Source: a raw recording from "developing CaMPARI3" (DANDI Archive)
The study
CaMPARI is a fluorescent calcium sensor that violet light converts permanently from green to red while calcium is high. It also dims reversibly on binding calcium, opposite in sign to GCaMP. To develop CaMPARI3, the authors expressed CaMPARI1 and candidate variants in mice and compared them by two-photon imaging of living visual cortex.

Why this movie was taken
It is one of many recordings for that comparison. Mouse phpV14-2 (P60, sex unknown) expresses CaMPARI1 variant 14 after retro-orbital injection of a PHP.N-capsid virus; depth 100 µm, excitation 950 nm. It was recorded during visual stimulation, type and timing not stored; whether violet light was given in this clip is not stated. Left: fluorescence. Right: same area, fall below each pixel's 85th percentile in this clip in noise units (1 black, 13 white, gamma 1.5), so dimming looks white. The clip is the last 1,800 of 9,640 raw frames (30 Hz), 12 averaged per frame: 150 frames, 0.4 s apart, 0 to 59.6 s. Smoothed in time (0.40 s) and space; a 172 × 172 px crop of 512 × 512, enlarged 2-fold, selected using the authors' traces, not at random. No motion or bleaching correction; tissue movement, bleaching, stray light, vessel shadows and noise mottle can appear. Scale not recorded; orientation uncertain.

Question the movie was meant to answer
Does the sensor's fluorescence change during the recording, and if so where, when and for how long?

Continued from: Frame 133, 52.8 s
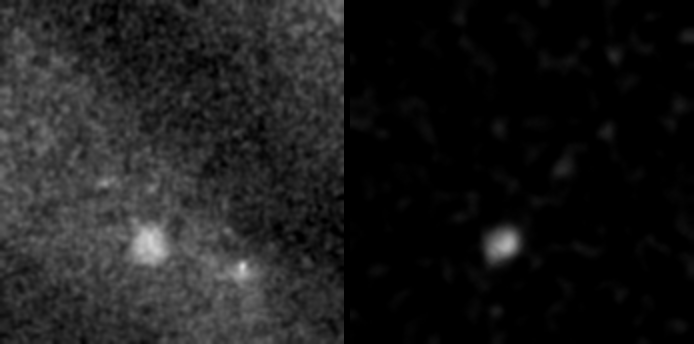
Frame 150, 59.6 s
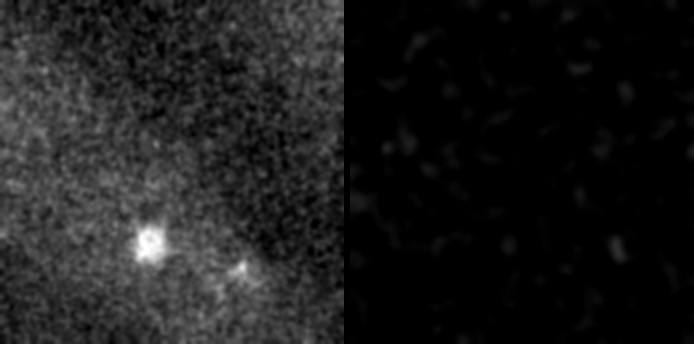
The cell clears its last large calcium load quickly and returns to near rest, with most of its sensor calcium-free. Its soma's deficit falls from substantial at 52.8 s to faint by 54.0 s as the soma brightens in place, about 2 s after the peak, and half of the loss is regained in about 1 s. This follows two overlapping dimmings, as near 26 s, yet is faster than that 3 s recovery. Repeated loading alone therefore need not slow clearance, which makes sparse firing a likelier cause of the earlier tail. Purified CaMPARI1 releases calcium with a half-time near 2.4 s (off-rate 0.29 per second, PMC6202339), so this variant in warm tissue probably unbinds faster.

A weaker dimming at 57.2 s is nearly gone by 58.4 s. The soma loses roughly 10% and the surrounding tissue about 6%, so a shared fall in light, a focus change or network activity may explain much of it; a small calcium rise in the cell remains possible.

The soma ends bright, a little below its level at 45 s, showing no large lasting loss from bleaching or photoconversion. Across the clip, this one cell gives repeated, reversible dimmings lasting about two to eight seconds, best explained by calcium, though their link to the visual stimulus remains unknown.

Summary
The patch is superficial visual cortex in a living mouse. One soma-sized cell, probably a neuron, expresses a CaMPARI1 variant that dims on binding calcium. Firing probably admits calcium through voltage-gated channels, and pumps and exchangers then clear it, so the sensor brightens again.

The cell starts dim and recovers by 2.0 s, then dips briefly around 3.2 and 5.6 s. A longer dimming builds in two steps from about 7 s, holds between 10 and 12 s and ends by 14.4 s. Another peaks at 16.4 s and leaves a shoulder, with a small dip at 20.8 s, until about 22.4 s. A fast dimming then appears by 23.6 s, is deepest at 26.4–26.8 s, and clears by about 31.2 s. The cell rests for about 16 s, with one slight patch-wide dimming at 42.0–42.4 s. It dims again from about 47.6 s, with peaks near 48.4–48.8 and 52.0 s, and is nearly recovered by 54.0 s. A weak dip at 57.2 s is ambiguous. The cell ends bright.

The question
The movie answers this clearly for where and when, partly for cause. Fluorescence changes strongly and reversibly in one soma, with dimmings lasting about two to eight seconds. The dim soma with a focused deficit at 0.0, 10.0, 26.4 and 52.0 s contrasts with the bright soma at 14.4, 45.2 and 59.6 s. The surrounding tissue dims at the same times, by roughly a third to a half of the soma's proportion in most large dips. It recovers sooner, as at 12.4, 25.2 and 52.4 s, so shared light loss cannot explain the soma's extra dimming. The small dips at 3.2, 42.4 and 57.2 s are largely shared. Bleaching or photoconversion cannot explain the recoveries. The soma neither moves appreciably nor spreads as it dims, so calcium is the likeliest cause, though focus shifts were not fully excluded. Stimulus timing is missing, so the movie cannot show whether vision drove the events, nor their spike counts.

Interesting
1. The tissue around the cell dims together with it. Axons and dendrites may share the network's activity: in mouse visual cortex imaged with other indicators, neuropil signals are coherent over at least 200 µm (PMC5519560). Small changes in light or focus would look similar. Confidence: high for the pattern, low for its cause. Test: a calcium-insensitive reference dye, and motion-corrected traces aligned to stimulus, running and pupil size.

2. The cell's large dimmings rise in steps of about a second, and new loads seem to add to old ones, near 9–10, 26 and 51–52 s. Clustered bursts are likely, but the easing before 26 s was partly shared with the tissue. The cell could instead be glial, with release from calcium stores, since its identity is unconfirmed. Confidence: moderate for steps, low for glia. Test: cell-type markers and simultaneous patch recording.

3. The cell regains half its loss in about 1 s after 12 and 52 s, but in nearly 2 s after 26.8 s. Purified CaMPARI1 releases calcium with a half-time near 2.4 s (PMC6202339), so this variant in warm tissue may unbind faster, with sparse firing slowing the middle recovery. Confidence: moderate. Test: stopped-flow measurement of this variant at body temperature.

